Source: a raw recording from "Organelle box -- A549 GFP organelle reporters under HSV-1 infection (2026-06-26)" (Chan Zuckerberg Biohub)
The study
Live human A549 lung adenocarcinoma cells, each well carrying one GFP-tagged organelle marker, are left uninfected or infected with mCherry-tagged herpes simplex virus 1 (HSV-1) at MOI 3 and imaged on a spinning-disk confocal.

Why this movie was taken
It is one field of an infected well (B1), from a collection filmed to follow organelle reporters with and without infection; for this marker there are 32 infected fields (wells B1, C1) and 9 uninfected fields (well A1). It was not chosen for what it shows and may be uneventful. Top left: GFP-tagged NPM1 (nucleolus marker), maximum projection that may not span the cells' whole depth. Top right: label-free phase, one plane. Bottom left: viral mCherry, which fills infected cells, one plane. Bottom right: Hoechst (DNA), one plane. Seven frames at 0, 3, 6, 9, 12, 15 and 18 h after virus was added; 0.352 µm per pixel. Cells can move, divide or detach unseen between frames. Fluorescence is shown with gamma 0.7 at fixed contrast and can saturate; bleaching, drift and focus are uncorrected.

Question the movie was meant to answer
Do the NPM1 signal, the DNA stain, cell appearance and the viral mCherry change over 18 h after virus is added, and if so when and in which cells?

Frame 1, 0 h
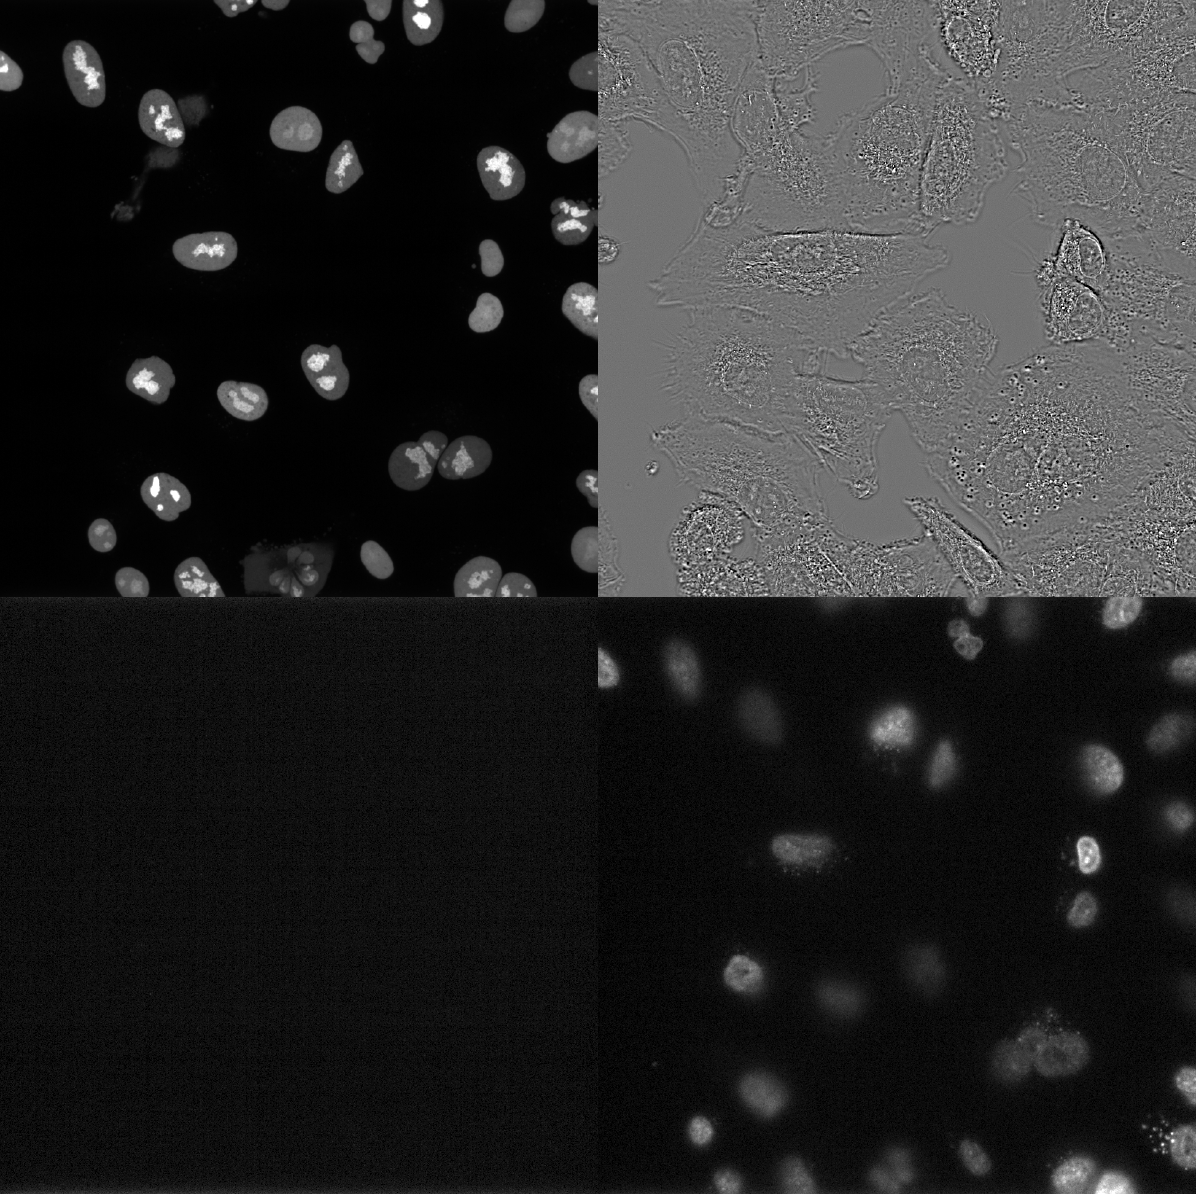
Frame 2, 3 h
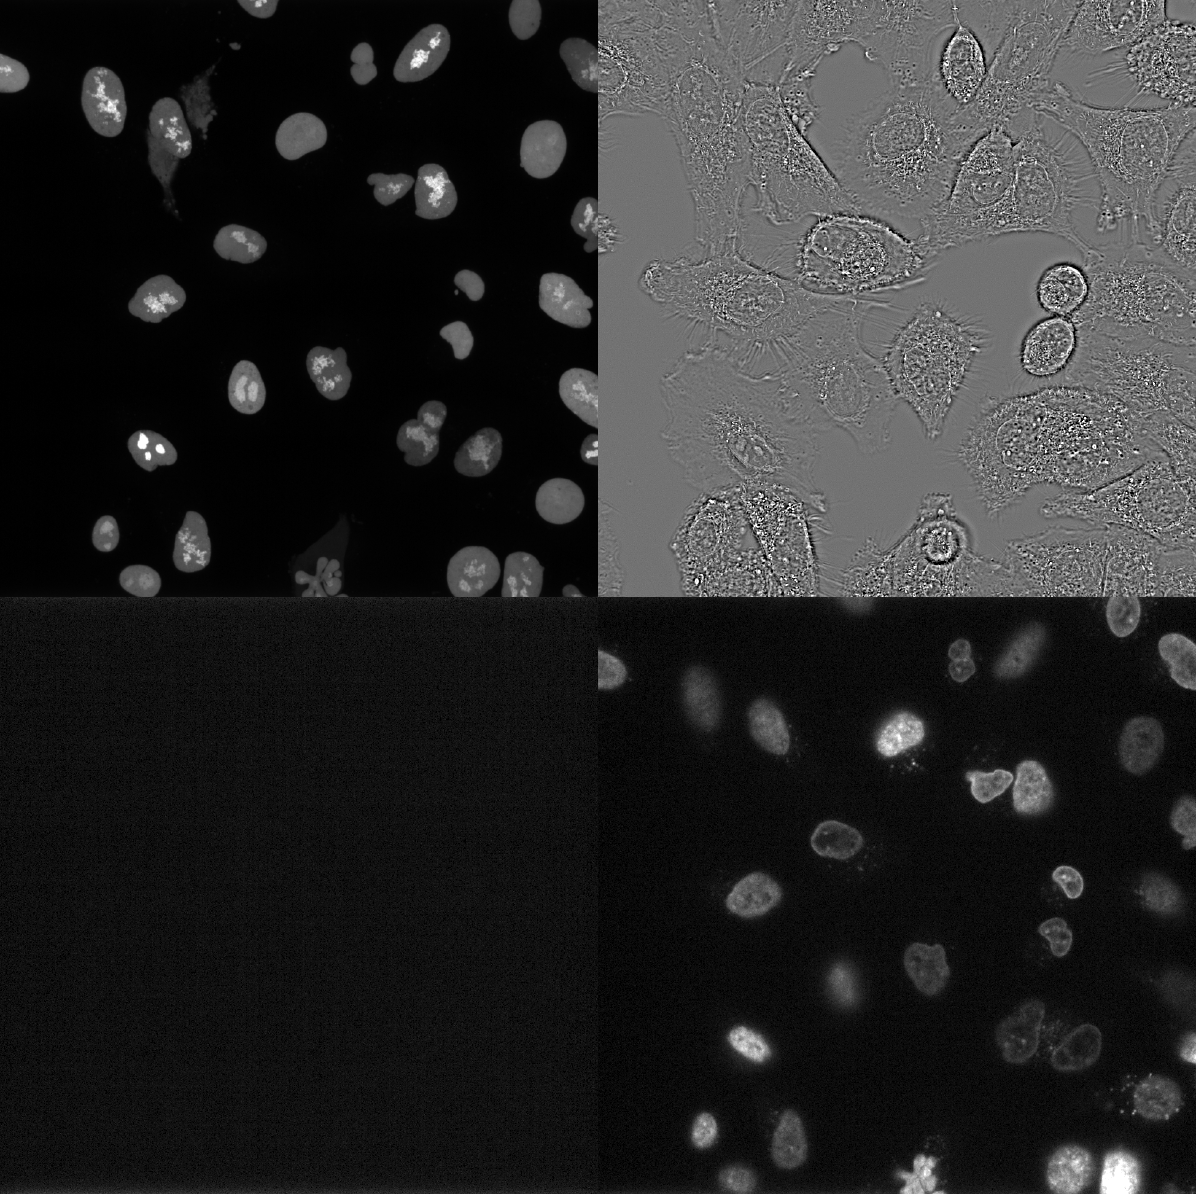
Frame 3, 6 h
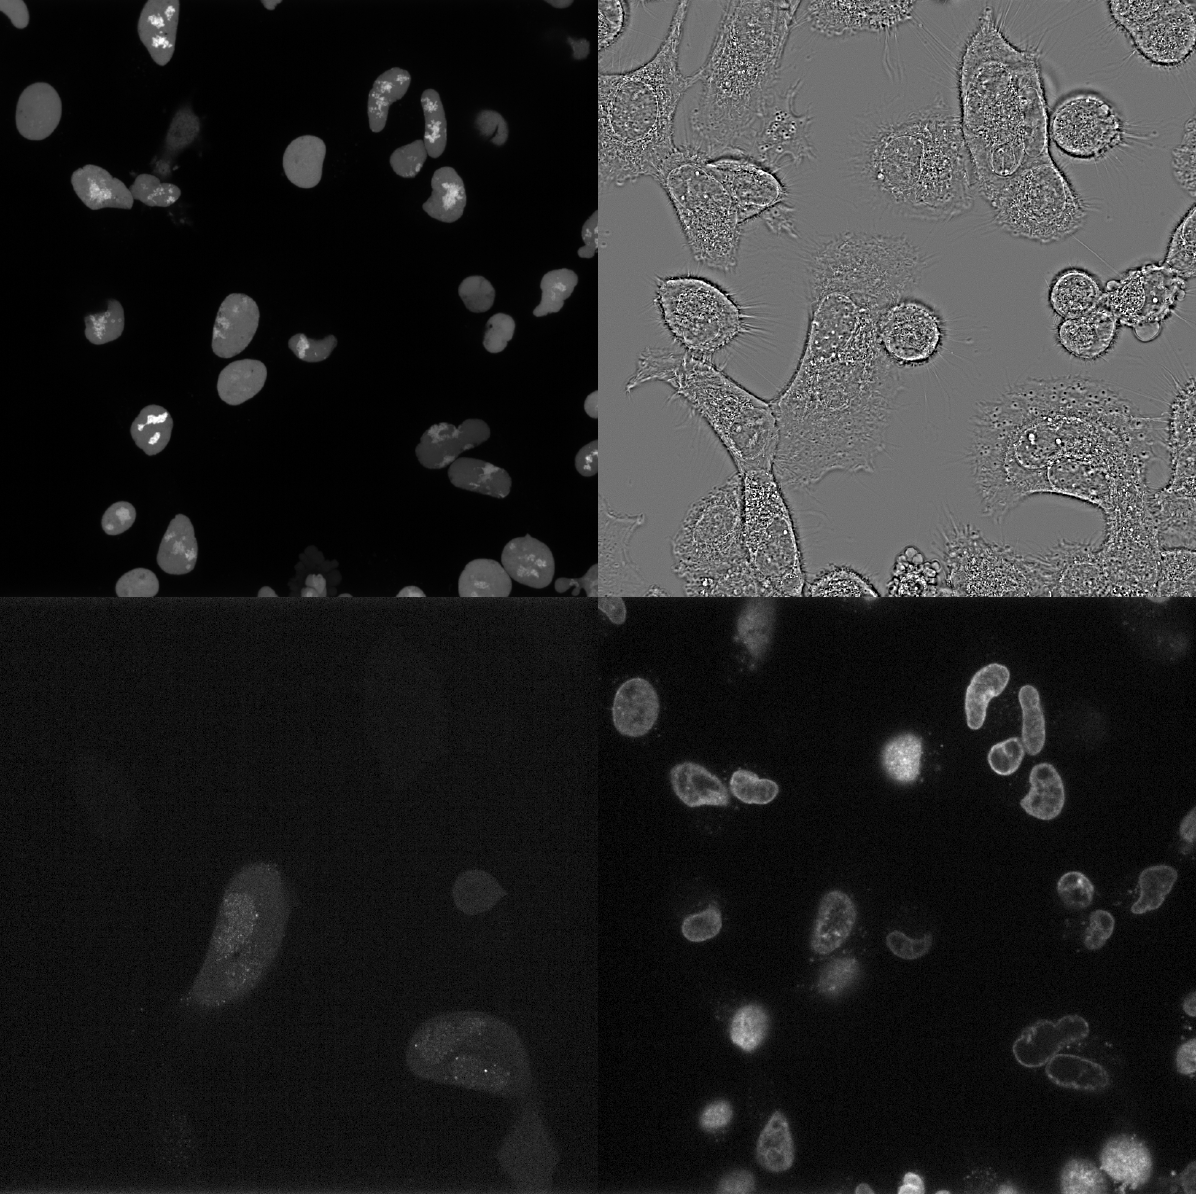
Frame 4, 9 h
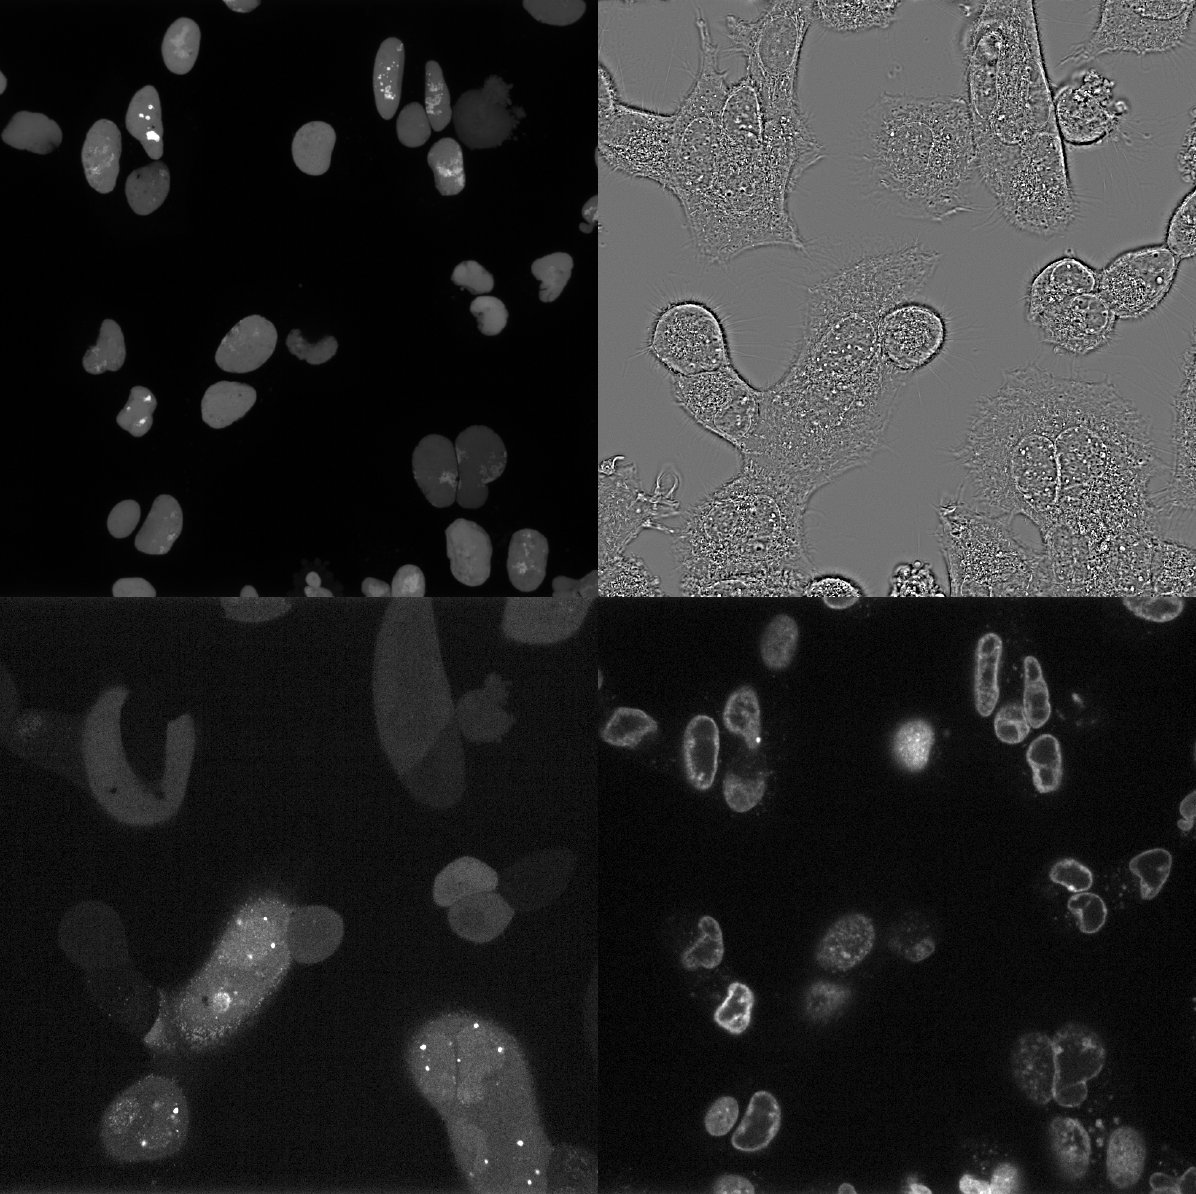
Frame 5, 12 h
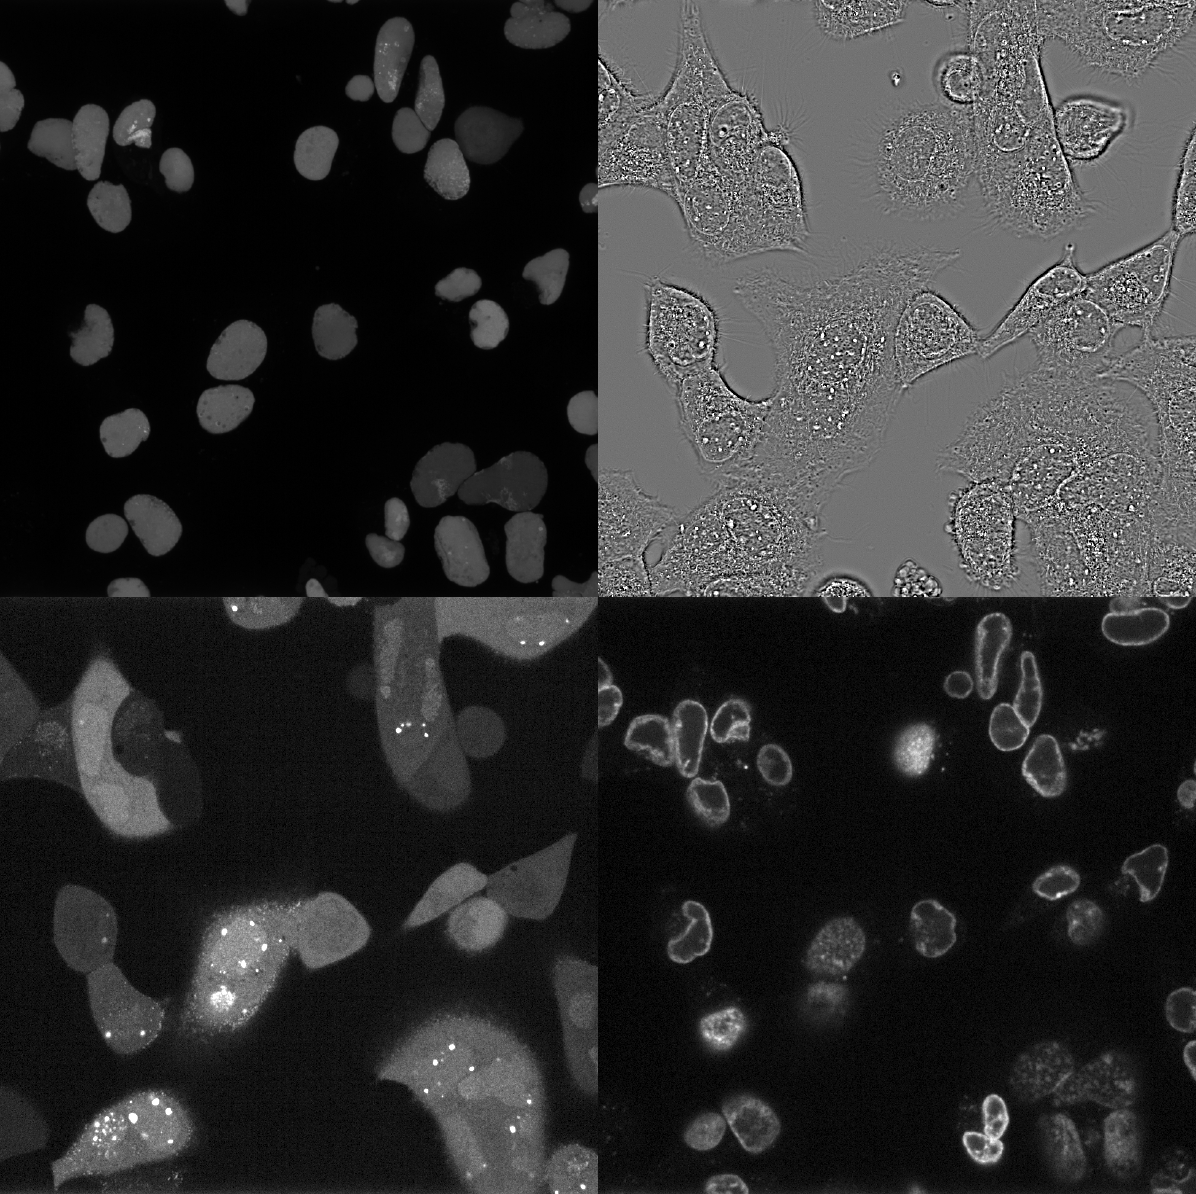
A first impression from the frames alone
Nucleolar granular component loosens across the field before any viral reporter is detectable. Frames: by 3 h many compact NPM1 masses are ragged or dimmer while mCherry is at background. The typical within-nucleus bright-to-dim ratio falls from about 3.6 to 2.6 (notes), similarly in both infected wells and not consistently in uninfected fields. At least two lower-left nuclei keep smooth nucleoli. Known: NPM1 retention depends on rRNA synthesis and RNA interactions, and NPM1 leaves nucleoli during HSV-1 infection. Inference: such an early, widespread change could come from incoming tegument proteins, immediate-early proteins made before the reporter can be seen, or a component of the inoculum. If so, the nucleolus reports infection earlier than the fluorescent virus does.

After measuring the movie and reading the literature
Nucleoli loosen before the viral reporter shows
Within three hours of adding herpes simplex virus, 22 of 38 followed nuclei lost over a fifth of their nucleolar contrast, against 3 of 43 in uninfected fields, while the virus's red reporter was still invisible; whether infection of each cell causes this is not tested.

The cause is untested: no movie has virus-free or inactivated inoculum, and the uninfected fields come from one well. What is seen is an early change in the nucleolus of A549 cells given HSV-1. At 0 h many nuclei of field B_1_2 hold compact, bright NPM1 masses; at 3 h recognisable nuclei, including the notched one near the centre, show lacy, dimmer ones, while mCherry is at background even when amplified. Following the same nuclei, 22 of 38 in three infected fields lost more than a fifth of their bright-to-dim ratio in 3 h, against 3 of 43 in three uninfected fields; 16 of 38 did not. Texture roughened in 28 of 38 against 20 of 43, though hardly on median in the main field's seven linked nuclei. It repeats in both infected wells.

Several numbers go the other way. An all-nuclei ratio did not fall at 3 h in the main field; the ratio at 3 h does not itself separate infected from uninfected (p = 0.9), only its change does; the number of nucleolar pieces did not differ; and nuclei with little contrast are already commoner in infected wells at 0 h.

GFP is a maximum projection and could distort nucleoli if nuclear height changed; without stacks this is not excluded. But nuclear area is stable in linked infected nuclei, edges are crisp, the texture difference persists in unsaturated nuclei, and uninfected fields with the same optics do not loosen.

I infer infection at about 68%. Compact-nucleolus cells beside loosened ones suggest cell-by-cell timing: of three readable at 9 h, two were late in mCherry (18th and 6th percentile) and one was at the median. They were hand-picked. A smooth low-contrast nucleus whose cell area was red by 9 h speaks against a strict rule, the automatic prediction test was inconclusive (n = 7), and contrast and mCherry are uncorrelated at 6 h. An inoculum effect (about 20%) stays open. By 3 h the nucleolus dims without a measured gain in nucleoplasm, so transfer there is not shown.

HSV-1 dispersal of NPM1, with UL24 involved, is known. The nearest paper opened judged B23 not markedly affected until after 8-14 h in fixed HeLa cells. What is left as new is a graded live change by 3 h. The record reports nothing of it. Virus-free and UV-inactivated inoculum, with 10-minute imaging per cell, would decide.

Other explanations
1. Inoculum component or handling acting on cells without infection (about 20%). For: no virus-free inoculum control; handling of the uninfected well unknown. Against: some neighbours stay compact for 6-9 h, and 2 of 3 read at 9 h were late in mCherry; but differing cell sensitivity could give this too.
2. Well-to-well difference in cell state or density (about 7%). For: one uninfected well only; low-contrast nuclei 20% vs 2% at 0 h. Against: the change occurs after 0 h in both infected wells.
3. Optics: focus, bleaching, saturation, projection (about 4%). For: Hoechst focus shifts between 0 and 6 h; GFP is a maximum projection that may miss depth, so a changed nuclear height could alter contrast; no stacks available. Against: ragged edges are crisp; linked nuclear area barely changes in infected fields (log2 0.02-0.04); uninfected fields share the optics and do not loosen; texture difference persists in unsaturated nuclei; 0 h saturation would hide part of the drop, not make it.
4. Different cells sampled, segmentation or linking (about 1-2%). Against: recognisable nuclei, and linked and unlinked measures agree in direction.

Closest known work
Nearest opened: PMC2885023 (Stow 2009): HSV-1, HeLa, MOI 5, fixed, endogenous B23/NPM. Says B23.1 is 'not markedly affected until after 8-14 h p.i.', in agreement with Callé 2008. Same protein and eventual dispersal. Differs: cell type, fixed antibody staining, earliest time described 7 h, no graded measure. Left as new: a graded live NPM1 change by 3 h, before this reporter is visible.
PMC3019417 (opened): UL24 is involved in, and sufficient for, B23 redistribution; no early time given.
PMC10535440 (opened passages): restates UL24-driven B23/nucleolin redistribution; images at 9 and 18 h.
PMC12204162 (opened passages): nucleolar ribosome-biogenesis factors move to VICE domains in HSV-1 infection; NPM1 before a reporter not in the passages read.
PMC9412354 (opened passages): KSHV; reviews HSV-1 nucleolar dispersal as partly dependent on the late protein UL24.
PMC4704560 (opened passages): NPM1 binds US11 and is relocalised in HSV-1 infection.
PMC5722503 (opened passages): Pol I inhibition lowers HSV-1 ICP0 transcripts; no HSV-1 nucleolar morphology in the passages read.
PMC2752995 (abstract only): nuclear chaperones reorganise at 2-3 h, MOI 10, so nuclear remodelling this early is known. Callé 2008 and Lymberopoulos 2007, 2011 were not opened.

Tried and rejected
All-nuclei ratio with looser segmentation: no drop in the main field at 3 h (2.32 to 2.99), since nuclei without nucleoli dominate; nuclei with C>1.8 and linked nuclei used instead, a choice made after seeing this. Piece count: no difference at 3 h (p = 0.07), so fragmentation is not claimed. Prediction of 9 h mCherry from 3 h loosening: inconclusive, n = 7. Cross-sectional C against mCherry at 6 h: none. Focus, bleaching and saturation: not the main cause; nuclear height cannot be checked without stacks. Transfer into nucleoplasm by 3 h: not shown.

